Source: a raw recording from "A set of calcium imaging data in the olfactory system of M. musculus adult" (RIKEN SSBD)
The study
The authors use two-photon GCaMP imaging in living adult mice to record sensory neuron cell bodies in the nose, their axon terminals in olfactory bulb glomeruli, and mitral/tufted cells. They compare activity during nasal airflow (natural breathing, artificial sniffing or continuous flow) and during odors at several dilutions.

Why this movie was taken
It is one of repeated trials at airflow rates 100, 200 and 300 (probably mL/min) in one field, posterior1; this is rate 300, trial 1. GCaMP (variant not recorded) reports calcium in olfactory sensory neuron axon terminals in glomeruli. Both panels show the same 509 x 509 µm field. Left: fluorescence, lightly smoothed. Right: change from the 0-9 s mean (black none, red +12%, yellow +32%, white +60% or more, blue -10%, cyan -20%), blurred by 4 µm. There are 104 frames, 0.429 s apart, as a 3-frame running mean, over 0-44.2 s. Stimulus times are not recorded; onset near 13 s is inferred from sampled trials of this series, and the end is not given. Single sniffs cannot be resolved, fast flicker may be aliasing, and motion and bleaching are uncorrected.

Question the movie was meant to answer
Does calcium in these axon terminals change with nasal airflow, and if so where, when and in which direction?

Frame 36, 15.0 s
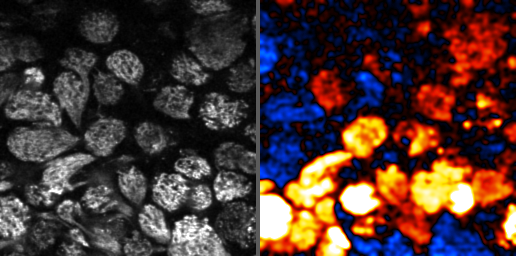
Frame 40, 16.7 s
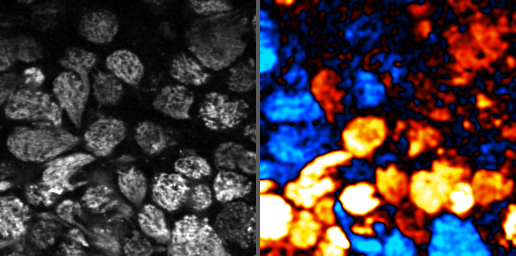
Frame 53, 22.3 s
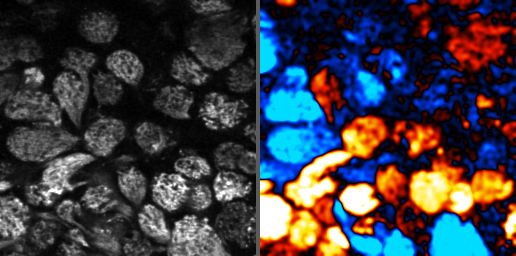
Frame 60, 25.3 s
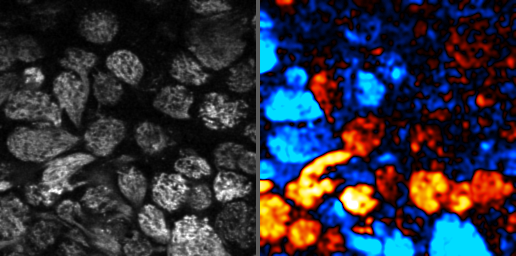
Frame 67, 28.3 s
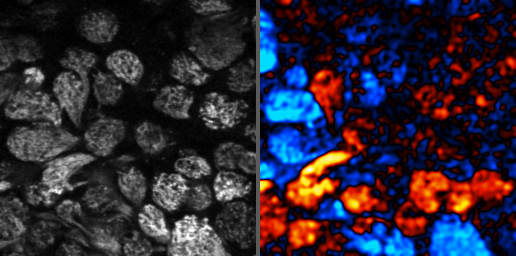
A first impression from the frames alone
Suppression behaves as a slow integrator, with delayed onset and delayed recovery. Seen: rises begin at 13.3 s and are strong by 14.2 s. Falls emerge about 14.6-15.0 s, deepen over several seconds, stay near their lowest level when the raised terminals collapse at about 24-25 s, and recover only partly over the next 20 s. Speeds also differ: the brightest and upper-left ones reach the display floor before the teardrop one, and the small dim one beside the upright glomerulus recovers first. Known: GABA-B and dopamine-D2 receptors inhibit these terminals, and sensory neurons can fire spontaneously. Inference: lateral presynaptic inhibition outlasting its trigger, or slowly silenced spontaneous firing, would fit. The differing speeds argue against one global signal. Suppression by plain airflow is itself less expected than mechanosensory excitation.

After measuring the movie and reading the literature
Plain airflow dims some smell terminals, recovering slowly
When air was blown through a mouse's nose, nerve endings in eight measured regions of the smell centre dimmed within seconds and brightened again more slowly than they had dimmed; the cause is untested.

What causes the falls is untested: these movies contain no drug, nose-cell, spike or clean-air control. What is seen is a repeatable dimming of some sensory nerve endings during plain airflow, with slow recovery, in one field.

All 8 measured falling regions dimmed in each of four rate-300 trials, 7 of 8 in one rate-200 trial and 6 of 8 in one rate-100 trial. Half-recovery took longer than half-fall in 45 of 45 measurable region-trials. At rate 300 it also outlasted the half-decay of seven of the eight raised regions in 32 of 32 cases. Two results narrow this. One weak raised glomerulus was slower still in 4 of 4 trials, and at rate 100 only 2 of 6 falls outlasted the slowest raised region. Slow return is therefore not special to suppression.

An automatic search found 9-13 falling regions per movie and none in a baseline comparison. Position, texture and background were stable. Frame averaging adds only about 0.2 s to a recovery, and region size or black level does not produce the slow return. A local blood-absorption or depth effect is not excluded without a reference channel.

The delayed onset is mostly a slow slope: fitted starts trail excitation by about 0-0.6 s in most regions. The fall time constant, 1.9-3.3 s, resembles calcium clearance in excited terminals after flow. If ongoing firing simply stopped, the fall would look like this (inference). Recovery differs between glomeruli: the small dim one needs 4.5-6.2 s, the upper-left 8-16 s. The first reader's argument against one uniform time course holds, though which recovers first varies by trial.

A slow integrator of visible excitation describes the rate-300 falls well (R2 0.92-0.98, 7 of 7), and 7 of 8 regions fall less at lower flow, as lateral inhibition predicts. Against it, fitted gain changes with flow, depth ignores nearby excitation (r 0.07-0.22), and the small dim glomerulus deepens (ratio 1.26 at rate 100) as excitation drops to 0.62 early and 0.19 late. That is one glomerulus and one trial. I give a nasal origin 45% and presynaptic inhibition 40%.

The record has no paper text, and the probable source, Iwata et al. 2017, could not be opened; its Figure 1D may show these falls. The nearest paper opened, PMC13116878, reports spiking- and airflow-dependent basal glomerular activity, but with lowered activity on blocking air. What may be new is the slow return after air-evoked dimming, best classed as a new case of known sensory-neuron inhibition.

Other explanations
1. Lateral presynaptic inhibition (GABA-B/D2), slow integrator, about 40%. For: a 2.6-7 s low-pass of mean raised signal fits 7 of 7 tested ROIs at rate 300 with R2 0.92-0.98; 7 of 8 depths decline with flow. Against: fitted gain rises from 300 to 100 in 6 of 7 (bottom ROI unfit at 100); depth does not follow nearby excitation (r 0.07-0.22, n=8); PMC7335155 cites evidence that GABA-B effects are largely intraglomerular. Saturation or specific wiring could rescue it. Needs antagonists: not available.

2. Washout of resident odour with slow re-accumulation, about 15% (within the 45%). For: slow return. Against: no clear flow dependence of fall speed; needs scrubbed air: not available.

3. Peripheral mechanosensory suppression, adaptation, spike block, cooling or drying, the other 30% of the 45%. Needs nose-cell recording and temperature control: not available.

4. Odour contaminant acting as antagonist/inverse agonist, about 8%. No blank.

5. Optical or haemodynamic artefact, about 7%. Against: drift <=0.3 px, texture correlation 0.93-0.99, stable dark background, opposite-sign and flat neighbours. No calcium-insensitive channel, so not excluded locally.

Processing check: a square fall through the 3-frame mean half-recovers in about 0.2 s; eroding ROIs to 60% or adding offset leaves medians at 5.3-21 s. Averaging, ROI edge and black level do not create the slow return. Single-plane excerpting cannot exclude an axial component.

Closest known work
Nearest opened: PMC13116878 (passages): basal glomerular activity in awake mice depends on spiking and airflow (nostril plugging lowers it to 0.78); cites airflow-induced OSN axon responses in about 50% of glomeruli. Same: ongoing, airflow-dependent, glomerulus-specific activity. Differs: less air lowers activity there; more air lowers some terminals here. What may be left as new: the air-evoked falls with slow return in this field, subject to the unread source.

PMC7335155 (passages): odour antagonism in OSN terminals and bodies; GABA-B/D2 discussed. Differs: odour mixtures.

PMC9354957 (passages): OSN bodies; variable spontaneous activity; cites Inagaki 2020 'Widespread inhibition, antagonism, and synergy in mouse olfactory sensory neurons in vivo', not openable; nearest known kind by title.

PMC3027679 (passages): deodorised air and imposed flow, mitral/tufted cells in rat. Differs: bulb output.

PMC7378796 (passages): sniff-locked OSN input; no sustained falls in passages read.

PMC5676773, not opened, abstract only: odour inhibition of basal OSN firing in flies.

PMC8260259: not in the open collection.

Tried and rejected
Drift, repeated frames, saturation, focus/texture and background change do not explain it; nor do 3-frame averaging, ROI edge or offset. Bleaching/drift explains part of the raw late deficit in trials 1 and 3. Long true onset delay: rejected for most ROIs. 'Small dim always recovers first' (my earlier statement): withdrawn, it was beaten in trial 3. 'Suppression alone is slow': rejected, 1 of 8 raised ROIs is slower still in 4 of 4 trials. Common low-pass of mean excitation: adequate at 300, gain differs at lower flow. A free-plateau recovery fit was degenerate and replaced. Flow end (~23.4 s) is inferred. Recoveries of 21 s mean half not reached. Several fits at 200 and 100 are unconstrained.

